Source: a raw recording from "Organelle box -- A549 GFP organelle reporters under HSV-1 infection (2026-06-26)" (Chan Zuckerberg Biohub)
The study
Live human A549 lung adenocarcinoma cells, each well carrying one GFP-tagged organelle marker, are filmed uninfected or with mCherry-tagged herpes simplex virus 1 (HSV-1) at MOI 3. The collection allows organelle reporters to be compared with and without infection.

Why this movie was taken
It is one of 9 uninfected control fields for the CLTA marker; 32 infected fields come from wells B6 and C6. Nobody chose it for what it shows. Top left: GFP-tagged CLTA, a marker for clathrin-coated vesicles, as a maximum projection that may not span the cells' whole depth. Top right: label-free phase reconstructed from brightfield, one plane. Bottom left: viral mCherry channel, one plane; no virus was added here. Bottom right: Hoechst (DNA), one plane. Spinning-disk confocal, 0.352 µm per pixel. Seven frames, at 0, 3, 6, 9, 12, 15 and 18 h after virus was added to the infected wells; cells can move, divide or detach unseen between frames. Fluorescence is reduced in size, with fixed contrast and gamma 0.7; the brightest parts can saturate. Bleaching, drift and focus are uncorrected. Fields of one well may overlap and are not independent replicates.

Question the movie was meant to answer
Without virus, what do the CLTA signal, the cells and their nuclei look like over 18 h, and does anything change?

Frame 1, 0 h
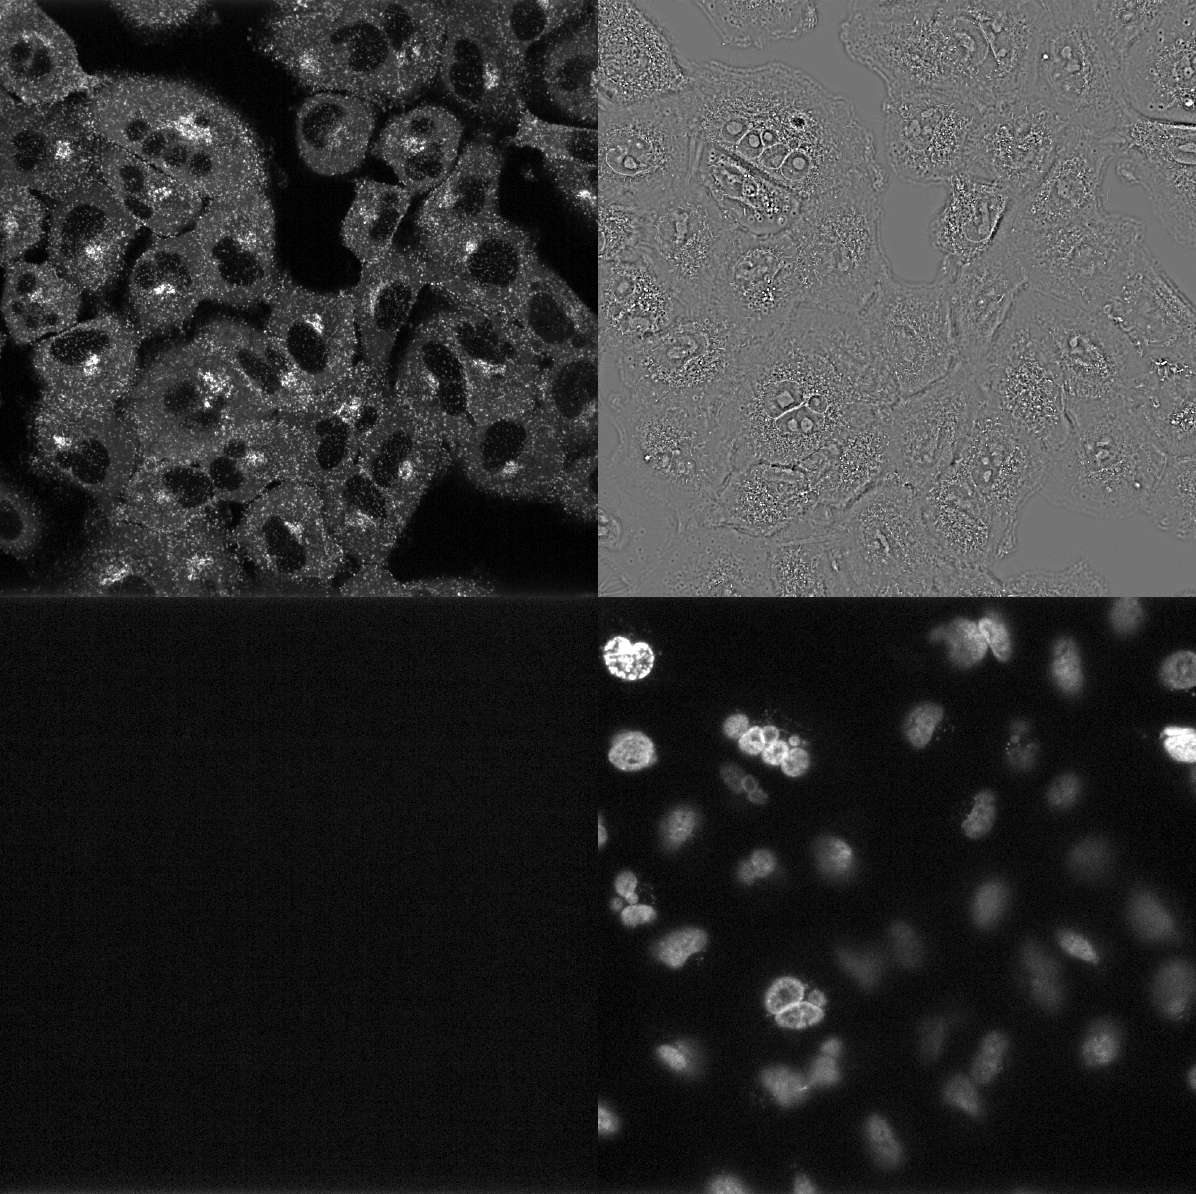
These A549 cells carry GFP-tagged clathrin light chain A, which joins heavy chains in the three-legged triskelions that assemble into cages around budding vesicles. In other cells, clathrin coats form and uncoat at the plasma membrane within about a minute and also bud cargo from the trans-Golgi network and endosomes, so frames 3 h apart can report only the distribution of coats, not single events. This uninfected well provides the baseline against which HSV-1 effects on trafficking can be judged.

The trafficking system looks intact at 0 h. Nearly every cell has scattered CLTA puncta, a diffuse cytosolic pool excluded from the nucleus, and a bright cluster beside the nucleus, probably trans-Golgi and recycling endosomes. The cells are spread in a partly confluent sheet with cell-free gaps, and the mCherry channel is dark, as expected.

Nuclei are already heterogeneous. One giant cell holds a row of rounded nuclei of unequal size, and others have clustered or fragmented nuclei, probably after faulty mitosis or failed cytokinesis; without virus, this cannot be viral cell fusion. One very bright, lobed nucleus has coarsely clumped chromatin, which could mean early mitosis or damage. Dim, blurred nuclei may simply lie outside the Hoechst plane.

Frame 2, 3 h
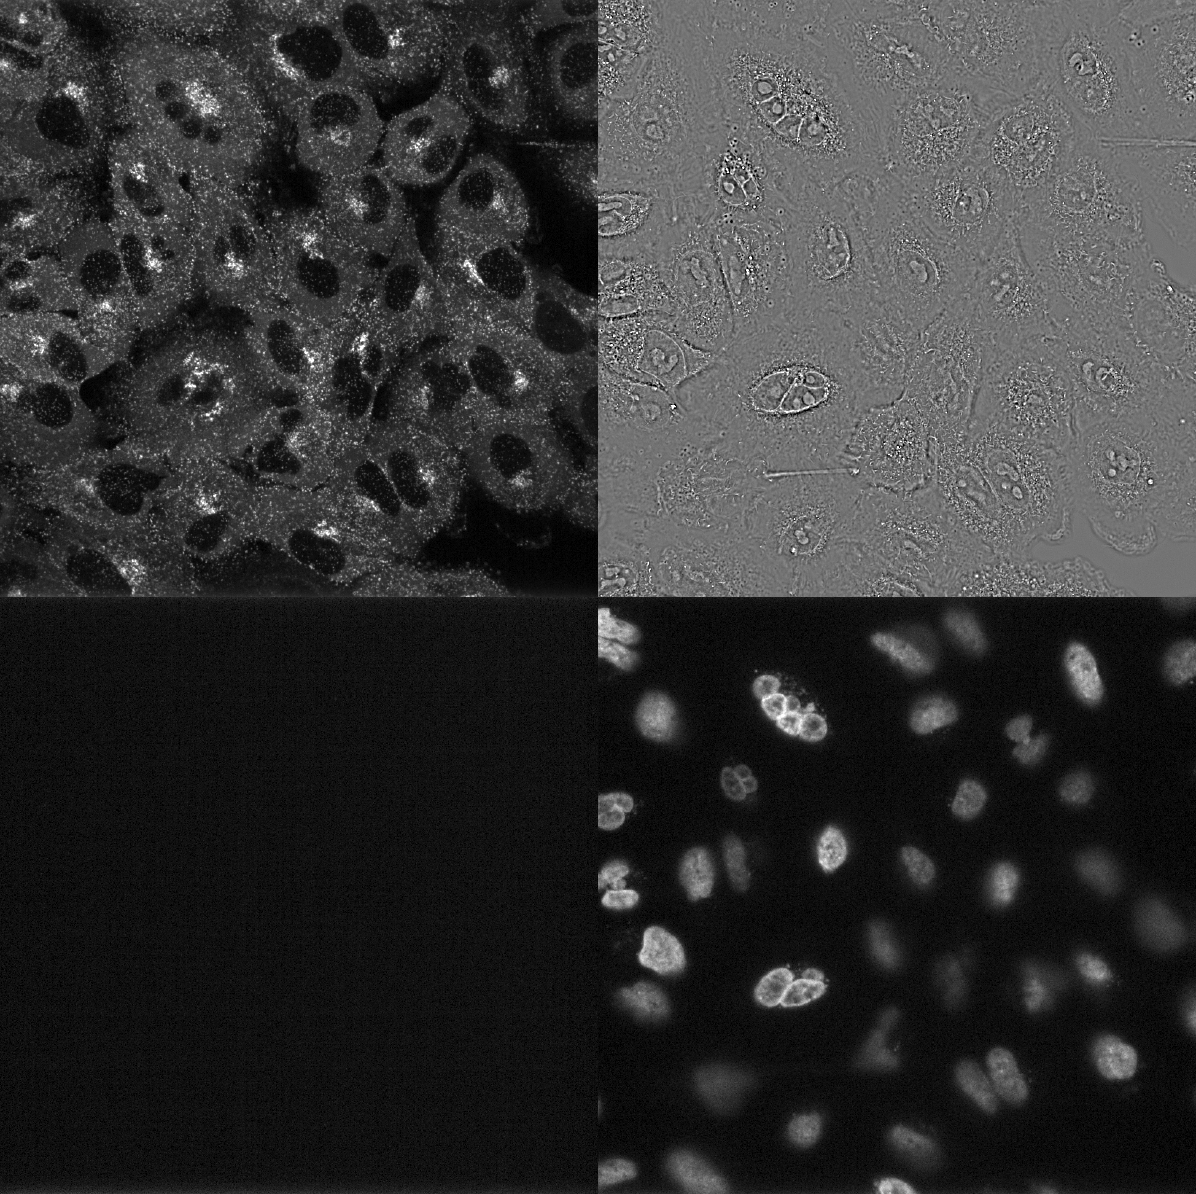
The uninfected sheet is spreading and rearranging, so open substrate is filled largely by migration. Cells beside the giant multinucleate cell have covered most of the large gap that bordered it, and the bare strip at the lower left has filled; CLTA-free area falls from about 16% to 6% of the field. The lower-right gap is smaller, with a thin curved lamella at its edge. The right-margin gap keeps its size but changes shape, as a cell with a very bright nucleus withdraws there.

Clathrin organization holds through this movement: scattered CLTA puncta, the cytosolic pool and juxtanuclear clusters all remain. This suggests continued trafficking, although it does not measure endocytic rate.

Two nuclei that lay side by side at the lower left now appear to be about 60 µm apart, joined by a straight process in phase with a faint Hoechst streak along it. They are probably sisters crawling apart with a chromatin bridge between them.

The giant cell's row of nuclei and the three-nucleus cluster below it persist, so these are stable multinucleate states and not passing mitotic figures. The very bright, lobed nucleus is gone from its place. Two elongated interphase-like nuclei lie nearby; they could be its daughters or its two lobes separated, but migration would also explain this. mCherry stays dark.

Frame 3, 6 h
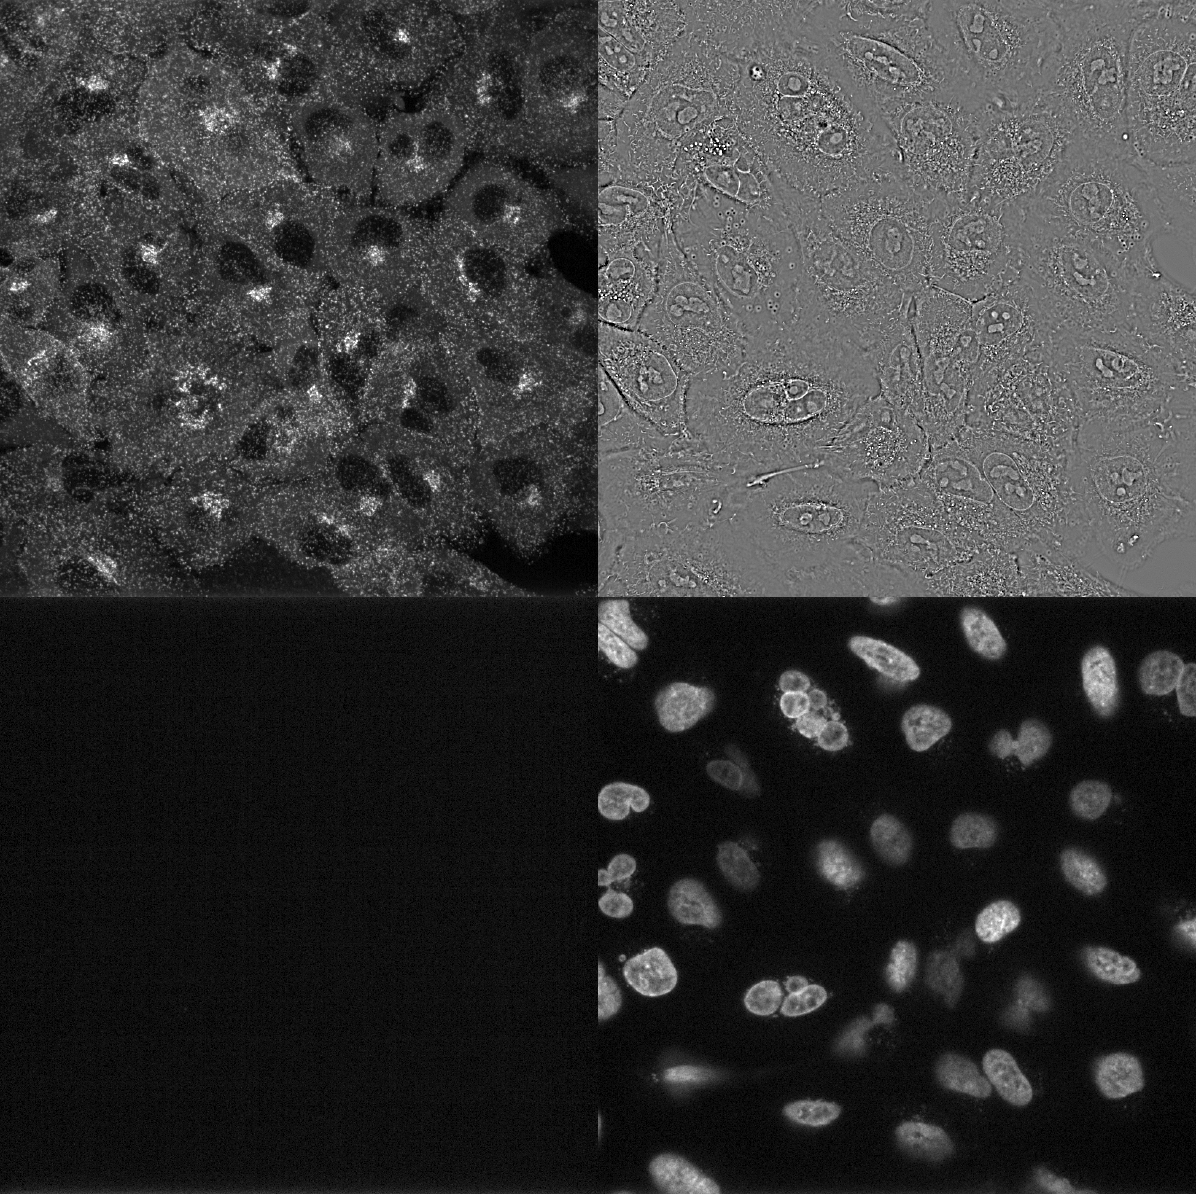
The uninfected cells keep spreading into the remaining open substrate. Cells along the right margin have moved into the gap there, leaving a small rounded opening, and the lower-right gap is smaller; only about 2% of the field is now free of CLTA signal. No clear mitotic figure is visible, so migration and spreading probably account for most of this, although a division could fall between frames.

Clathrin remains distributed between peripheral CLTA puncta and juxtanuclear clusters. More puncta now overlie the nuclear shadows, and many clusters look tighter. Flatter cells would bring surface coats and the nuclei closer to the same plane, and many nuclei are indeed sharper; a focus shift could do the same, so this is not evidence of increased endocytosis.

The giant cell and the three-nucleus cell retain their clusters, and in the latter CLTA patches surround the nuclei, suggesting Golgi or endosomal membranes arranged around the whole group. The small cluster below the giant cell now shows mainly one oval nucleus, probably through rotation or movement out of plane, not nuclear fusion. The probable chromatin bridge and its process persist, and the nucleus at one end is drawn out toward it, as if under tension. mCherry stays dark.

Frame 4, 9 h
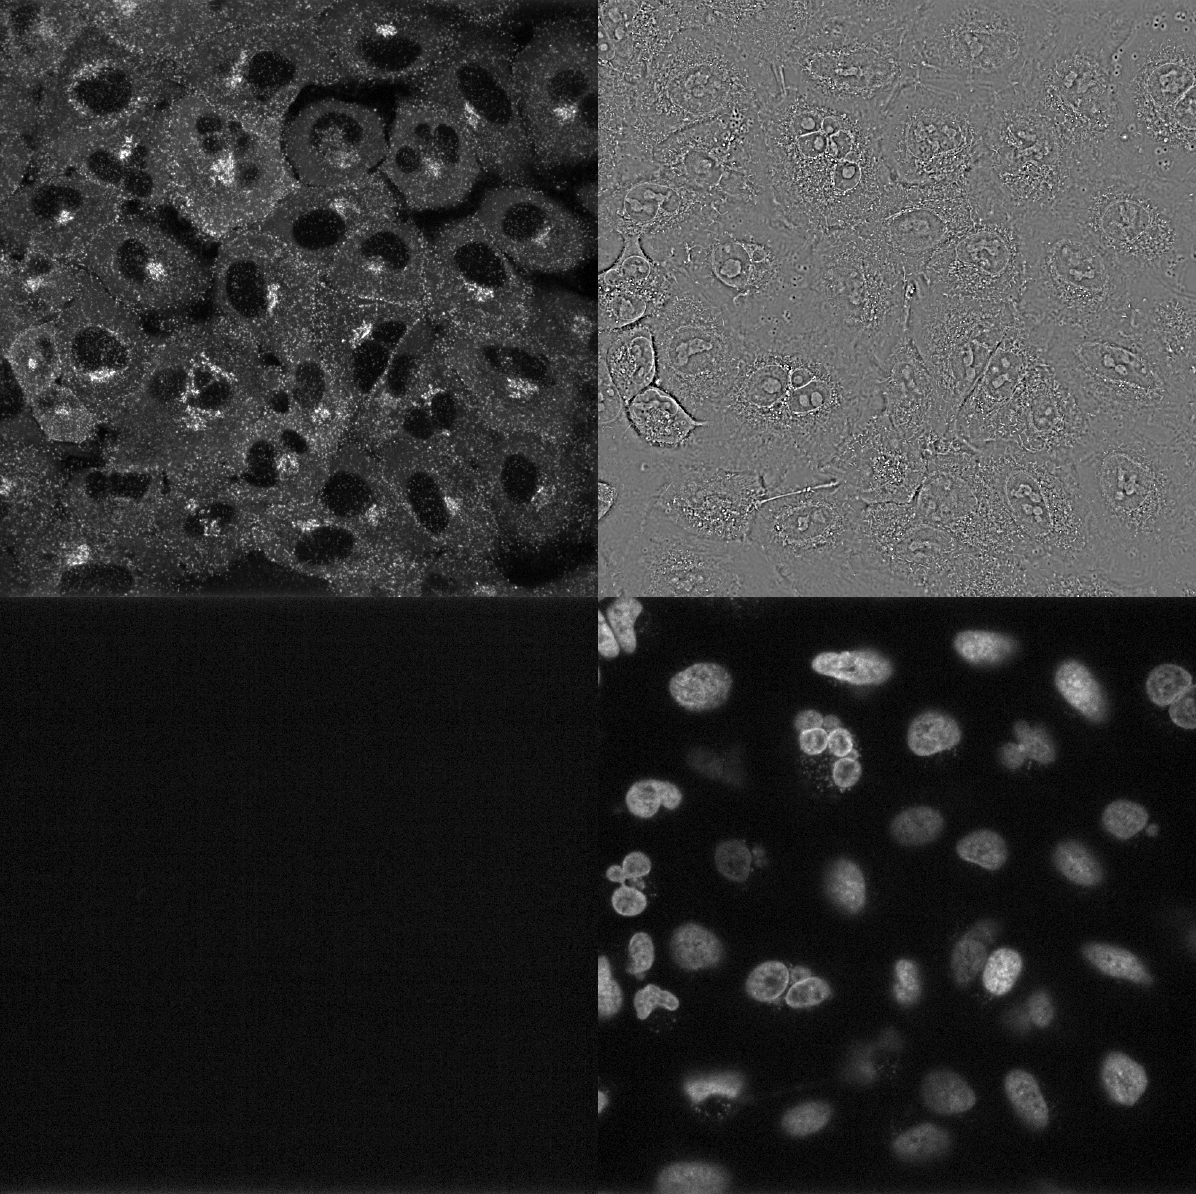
A cell near the left margin has probably divided between frames. At 6 h it had one large nucleus with a small satellite body. Now two small, compact cells lie there with strong phase edges and a smaller nucleus each, one bent or lobed, as if they have not fully respread after mitosis. Each already has CLTA puncta and a brighter juxtanuclear patch. The satellite and the lobed nucleus suggest imperfect chromosome segregation, a plausible source of this sheet's abnormal nuclei. No mitotic figure was caught, so cells moving in remain possible.

Elsewhere the clathrin pattern is stable. Fewer puncta overlie the nuclei and nuclear shadows are sharper, reversing the 6 h change and favouring a focus shift there. Dark CLTA seams separate several upper-right cells, but phase shows no matching bare openings, so thin lamellae may lie outside the projection; true retraction is not established.

The giant cell's nuclei have rearranged from a row into an arc around its CLTA cluster, and the three-nucleus cell keeps its surrounding patches. mCherry remains dark.

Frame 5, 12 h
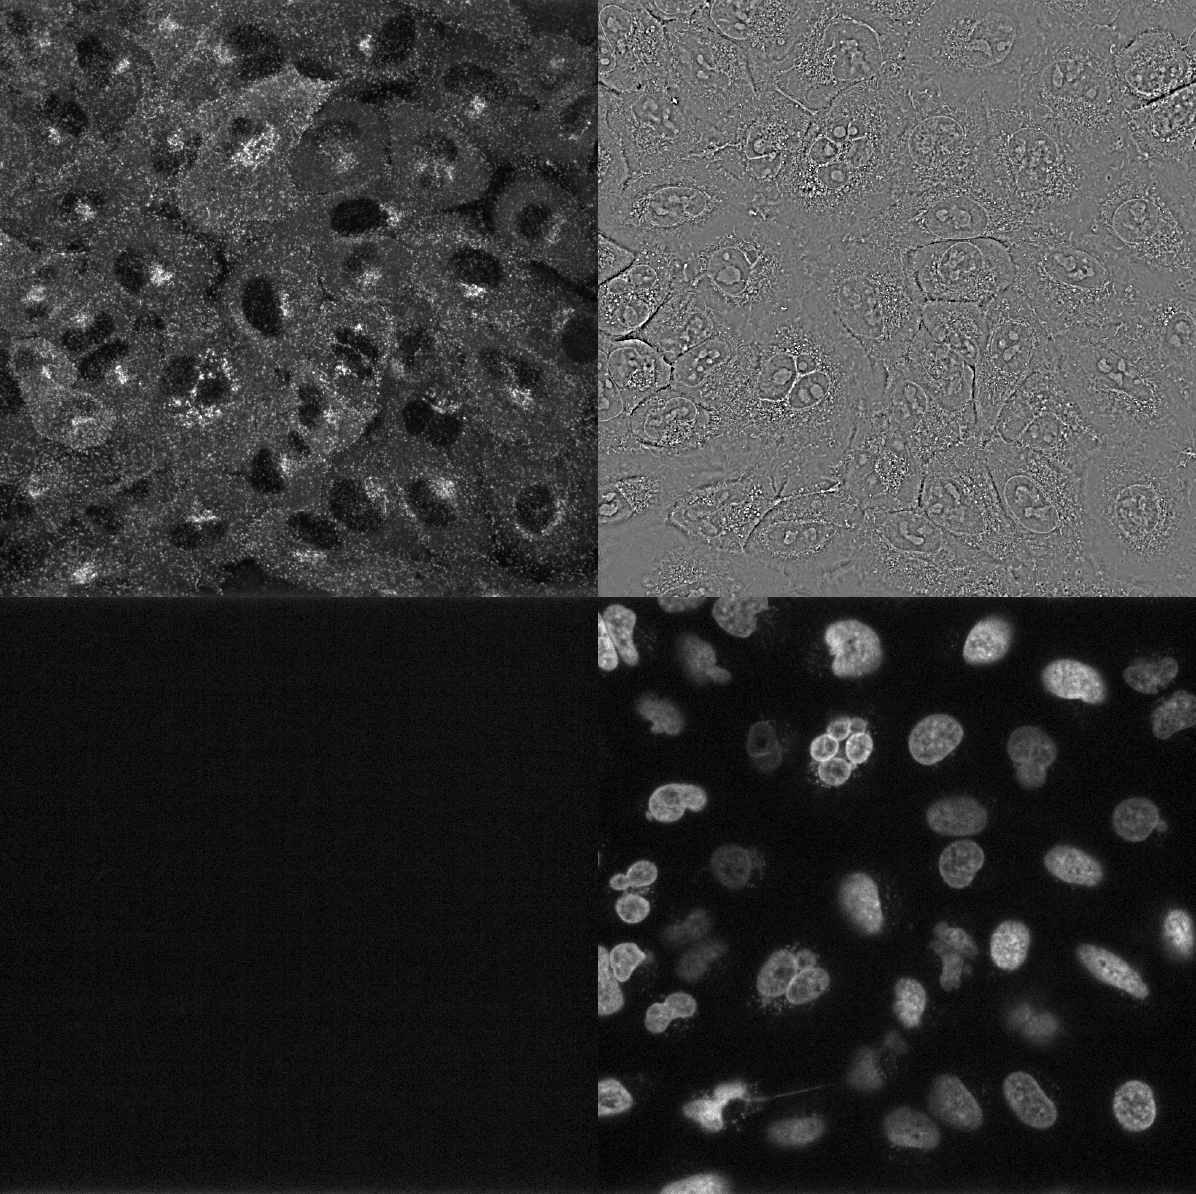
Division is probably now adding cells to this uninfected sheet. On the left, where a single large oval nucleus lay at 9 h, two smaller nuclei lie side by side, with CLTA clusters on their outer sides, as expected if each daughter rebuilt its own Golgi and endosomal centre. Two irregular nuclei likewise flank the former place of another large nucleus at the upper left, though migration could explain those. The compact pair at the left margin has respread, supporting the 9 h division reading.

The giant cell's nuclei have drawn into a tight ring around its CLTA cluster, perhaps pulled together by microtubule motors. Its CLTA looks brighter and covers the nuclear shadows, which could reflect changed cell height.

Right of the sheet's centre, a nucleus has become irregular and its CLTA shadow is crossed by bright lines; it could be a pair reforming after mitosis or a product of faulty segregation.

At the lower left, the Hoechst thread along the process seen since 3 h is now sharp. It runs from a bright, indented nucleus toward a blurred one, so it is probably a chromatin bridge that has outlasted mitosis by at least 9 h. Elsewhere, induced bridges last a median of about 10 h and break under actomyosin force (PMC7347108). Clathrin remains punctate and juxtanuclear; mCherry stays dark.

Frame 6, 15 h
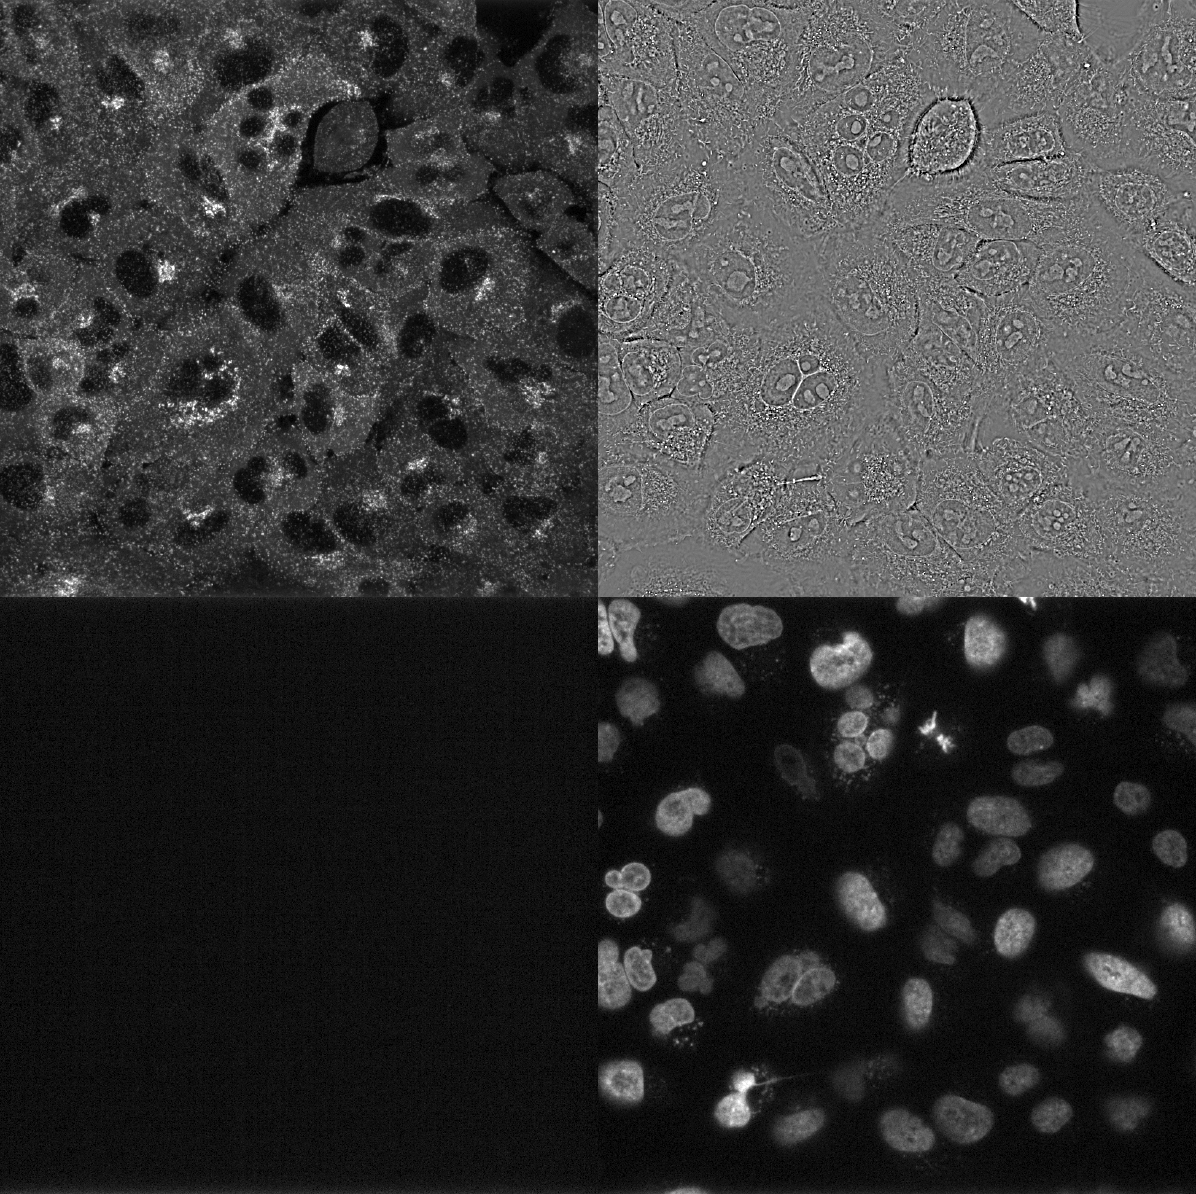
Division is now unmistakable in this uninfected sheet. Beside the giant cell, where a large oval nucleus lay at 12 h, a cell has rounded up inside a bare rim crossed by retraction fibres. Its chromatin is condensed into two bright, ragged masses, probably anaphase, though a distorted metaphase is possible. Its CLTA is nearly diffuse with no juxtanuclear cluster, fitting the Golgi and endosomal dispersal known in mitosis. A second cell, cut by the upper field edge, has also rounded up and shows a sliver of condensed chromatin, so it is probably mitotic too; a new gap has opened beside it, perhaps as it pulled in.

Paired smaller nuclei replace single ones at several sites right of centre, at the right margin and at the lower right. Some pairs sit in compact neighbouring cells, so several divisions probably finished unseen. The irregular nucleus right of centre is now two elongated nuclei with a CLTA-lined boundary between them, as expected of reformed daughters.

The giant cell's nuclei have loosened around their CLTA cluster and its brightening has faded, consistent with a reversible change in height or focus. The Hoechst thread persists. The bright nucleus at one end has drawn into two rounded bodies, while the other end still points to the blurred nucleus, which favours a bridge under tension; a dying cell is also possible. mCherry stays dark.

